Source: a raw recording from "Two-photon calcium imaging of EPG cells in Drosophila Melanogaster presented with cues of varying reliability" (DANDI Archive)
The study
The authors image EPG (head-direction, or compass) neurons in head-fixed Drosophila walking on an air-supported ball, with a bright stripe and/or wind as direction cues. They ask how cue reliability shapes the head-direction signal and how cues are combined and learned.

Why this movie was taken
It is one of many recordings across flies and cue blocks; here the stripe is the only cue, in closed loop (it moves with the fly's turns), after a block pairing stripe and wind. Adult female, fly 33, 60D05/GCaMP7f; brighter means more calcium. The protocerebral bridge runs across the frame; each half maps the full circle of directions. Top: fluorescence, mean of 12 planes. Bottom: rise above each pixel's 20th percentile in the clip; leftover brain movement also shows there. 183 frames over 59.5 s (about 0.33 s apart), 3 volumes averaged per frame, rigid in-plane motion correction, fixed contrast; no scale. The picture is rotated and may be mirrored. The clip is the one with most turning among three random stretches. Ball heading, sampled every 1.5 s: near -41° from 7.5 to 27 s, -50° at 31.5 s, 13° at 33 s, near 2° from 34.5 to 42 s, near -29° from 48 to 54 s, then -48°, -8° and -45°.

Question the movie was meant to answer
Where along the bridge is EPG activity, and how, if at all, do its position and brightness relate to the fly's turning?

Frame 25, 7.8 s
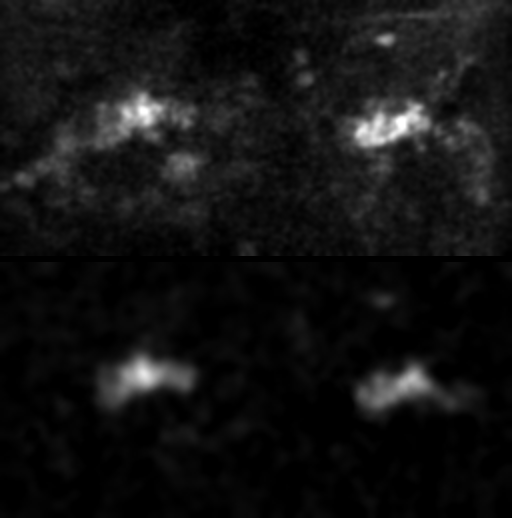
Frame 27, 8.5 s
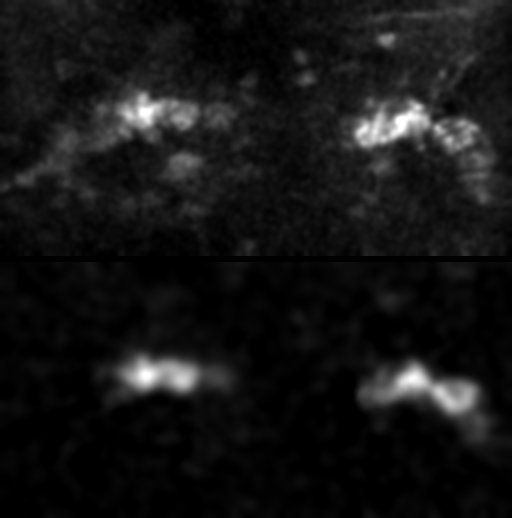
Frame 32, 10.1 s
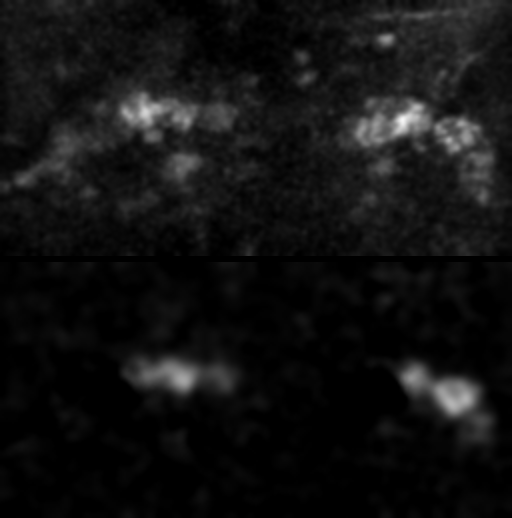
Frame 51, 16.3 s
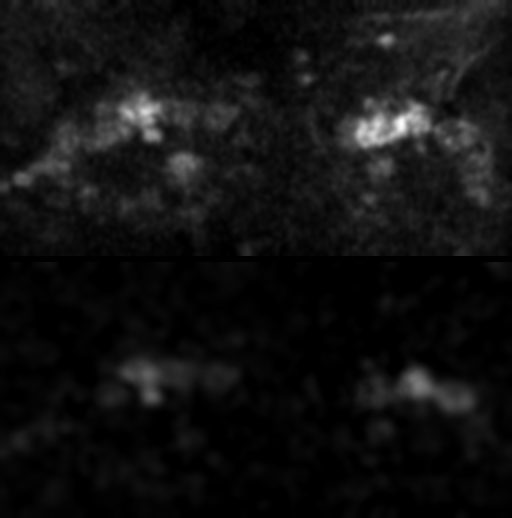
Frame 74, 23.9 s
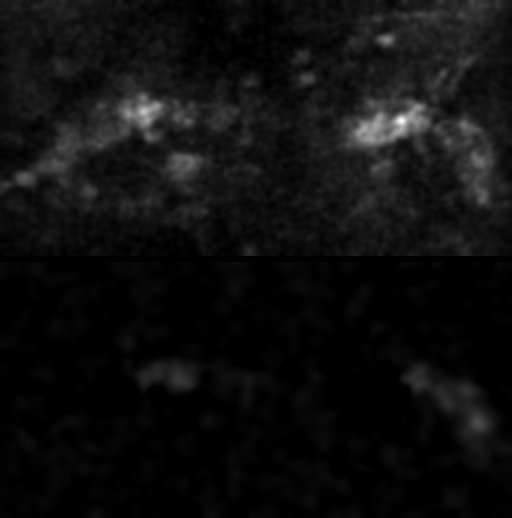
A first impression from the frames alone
After each of three large turns that end in rest, the bump keeps moving in the direction of that turn as drive falls. The notes treat the forward overshoots (8.5-10 s and 48-49.7 s) and the late backward slide (33-34.7 s) separately. Together, all three continue in the sense of the turn just finished, by about half to one glomerulus, as activity weakens and sampled heading stays steady or slightly reverses. Forward overshoots follow falling heading; the backward one follows rising heading. Random drift would not be expected to share the turn's sign each time. This is inference: persistent PEN rotation activity, or rotation drive outlasting the turn while stripe input weakens, could carry the bump on. Slow GCaMP7f decay and unsampled heading could explain part of it. The per-pixel baseline could exaggerate it, because often-active compartments reach baseline first.

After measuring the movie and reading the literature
One compass overshoot after a turn, no rule
After one of three turns a fly's brain compass signal clearly ran on past where the sampled heading had settled; the second case is marginal, the third is absent, and 12 stops in five other recordings do not establish any carry-on in the direction of the turn.

EPG neurons hold a bump of activity on the protocerebral bridge that follows heading. The first reader proposed that after three turns the bump coasts on in the direction of the turn just made. The test that would settle this, full-rate ball heading through each stop, cannot be run here: heading comes once per 1.5 s. The tests I could run do not establish the rule.

One of three events is clear. Heading reads -40 deg at 7.5 s and stays within 2 deg of that, yet by 9.5 s compartments ahead of the bump have brightened about two- to threefold in both halves (frames 26-28). Raw fluorescence with one constant background shows the shift at every path width tried. The displaced activity fades with a half-time near 2.4 s, whereas the same compartments empty in 0.14-0.4 s after a brief visit at 31.7 s, so indicator decay is not the cause. The step is 29 deg on raw, against at most 7 deg late in rest.

The second is marginal. The bump had arrived by 32.4-32.7 s; then the trailing side fades and one left compartment rises slightly. The raw phase still shifts 7 deg with the turn, equal to the largest late-rest step, while the right raw centroid goes slightly the other way. The third is absent: leading compartments peak at 47.7-48.1 s, and the two halves then move in opposite senses on raw.

Across 12 stops in five other movies, 7 moved with the turn at 1.5 s and 6 at 3 s (p 0.51 and 0.81). In the three better-tracked movies it was 5 and 4 of 7, mean +8 and +11 deg (p 0.31 and 0.41). That leans towards the claim, so a modest bias is not excluded, but nothing here shows one.

The best explanation is one transient change in bump-to-heading offset plus unequal fading (about 0.7). The shift in event 1 is seen; its cause is untested. A short unsampled rotation that the bump failed to undo, hinted at by a fluorescence flare at 8.5 s, and an offset shift of the attractor fit about equally. PEN momentum is unlikely, as published lags are 0.12-0.2 s, but PEN cells were not imaged. Plane averaging could hide axial motion, though other structures did not brighten.

The source paper says the bump is stable at rest and leaves immobility out of its accuracy measure; I found no post-stop analysis in the passages read. Departures of the bump from heading are already described in PMC5440168. What is left is one example, in one fly, with a stripe in view.

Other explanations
1. Unsampled ball rotation between 7.5 and 9 s drove event 1 (about 0.4 for that event). For: one heading sample per 1.5 s; summed fluorescence flares at 8.2-8.5 s. Against: heading reads -41 to -42 at 9-12 s while the bump stays displaced about 3 s. Needs 50 Hz heading; not testable here.

2. Offset wander or stripe-map inconsistency (about 0.4 for event 1). For: at heading near -40 the right centroid is about 57 at 10 s and about 38 at 20 s, and 36 at heading -50 at 31.5 s. Against: event 1 exceeds late-rest steps, above all on raw (29 against 7 deg).

3. Persistent rotation drive such as PEN momentum (about 0.1 as a rule). For: sign and size of event 1; 5 of 7 better-tracked stops. Against: published lags of about 0.1-0.2 s; 7 of 12 stops, p 0.51. PEN cells were not imaged.

4. Slow GCaMP decay. Rejected for event 1, where compartments rise and fast fading is seen elsewhere. Unequal fading accounts for most of event 3 and of the right half in event 2.

5. Percentile baseline. Rejected for event 1. It enlarges event 2 (14 to 7 deg) and sets the sign of event 3.

6. Video-to-heading misalignment. Best lag about 0.3 s in the main movie, too small.

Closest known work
Nearest: PMC5440168 (Turner-Evans 2017; passages opened). EPG and P-EN imaging; P-EN spikes follow rotation by about 0.12-0.13 s; the PVA tracks heading with some drift and larger low-frequency shifts in darkness; the model predicts diffusion. Same: the bump departs from heading. Differs: lag far shorter, drift described in darkness rather than with a stripe. Left as new: at most one example of an excursion of about 3 s after a stop with a stripe in view.

PMC10881393 (passages opened): about 200 ms delay from heading change to EPG calcium in the bridge; too short for event 1.

PMC12321575 (source; passages opened): stable bump at rest stated; rest excluded from accuracy.

PMC9729112 (passages opened): slow representational drift even in control experiments; much slower than here.

PMC4704792 (a lead from memory, tried as the 2015 ellipsoid-body bump paper): not in the open collection, not read.

Searches in checks found no report of turn-signed post-stop carry-on.

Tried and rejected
Processing: the mean of 12 planes could hide axial motion. Three cell-body-like spots dim by 6-19% across event 1 and a trachea-like region stays flat (109 to 108), so general brightening or refocus onto the leading compartments is unlikely but not excluded. Averaging 3 volumes (0.33 s) is too short to create a 3 s hold. The clip was picked for most turning, so event frequency cannot be generalised. In-plane motion <=0.2 display px. Saturation about 0.1% of pixels.

Tracking: normalised phase slips at low activity. Phase follows sampled heading poorly in 15982004 (r of changes about 0.1) and 15981948 (0.2-0.35); results are given with and without them. My stop rule picks 34.5 s (last step falling) rather than the reader's 33 s, so event 2 was measured separately. Deconvolution (tau 0.5, 1.0 s) keeps event 1, puts the event 2 bump in place by 32.4 s and gives no sustained forward run on the left after 48 s; in event 2 it still shows a slow further slide. An id guessed from memory was unrelated.

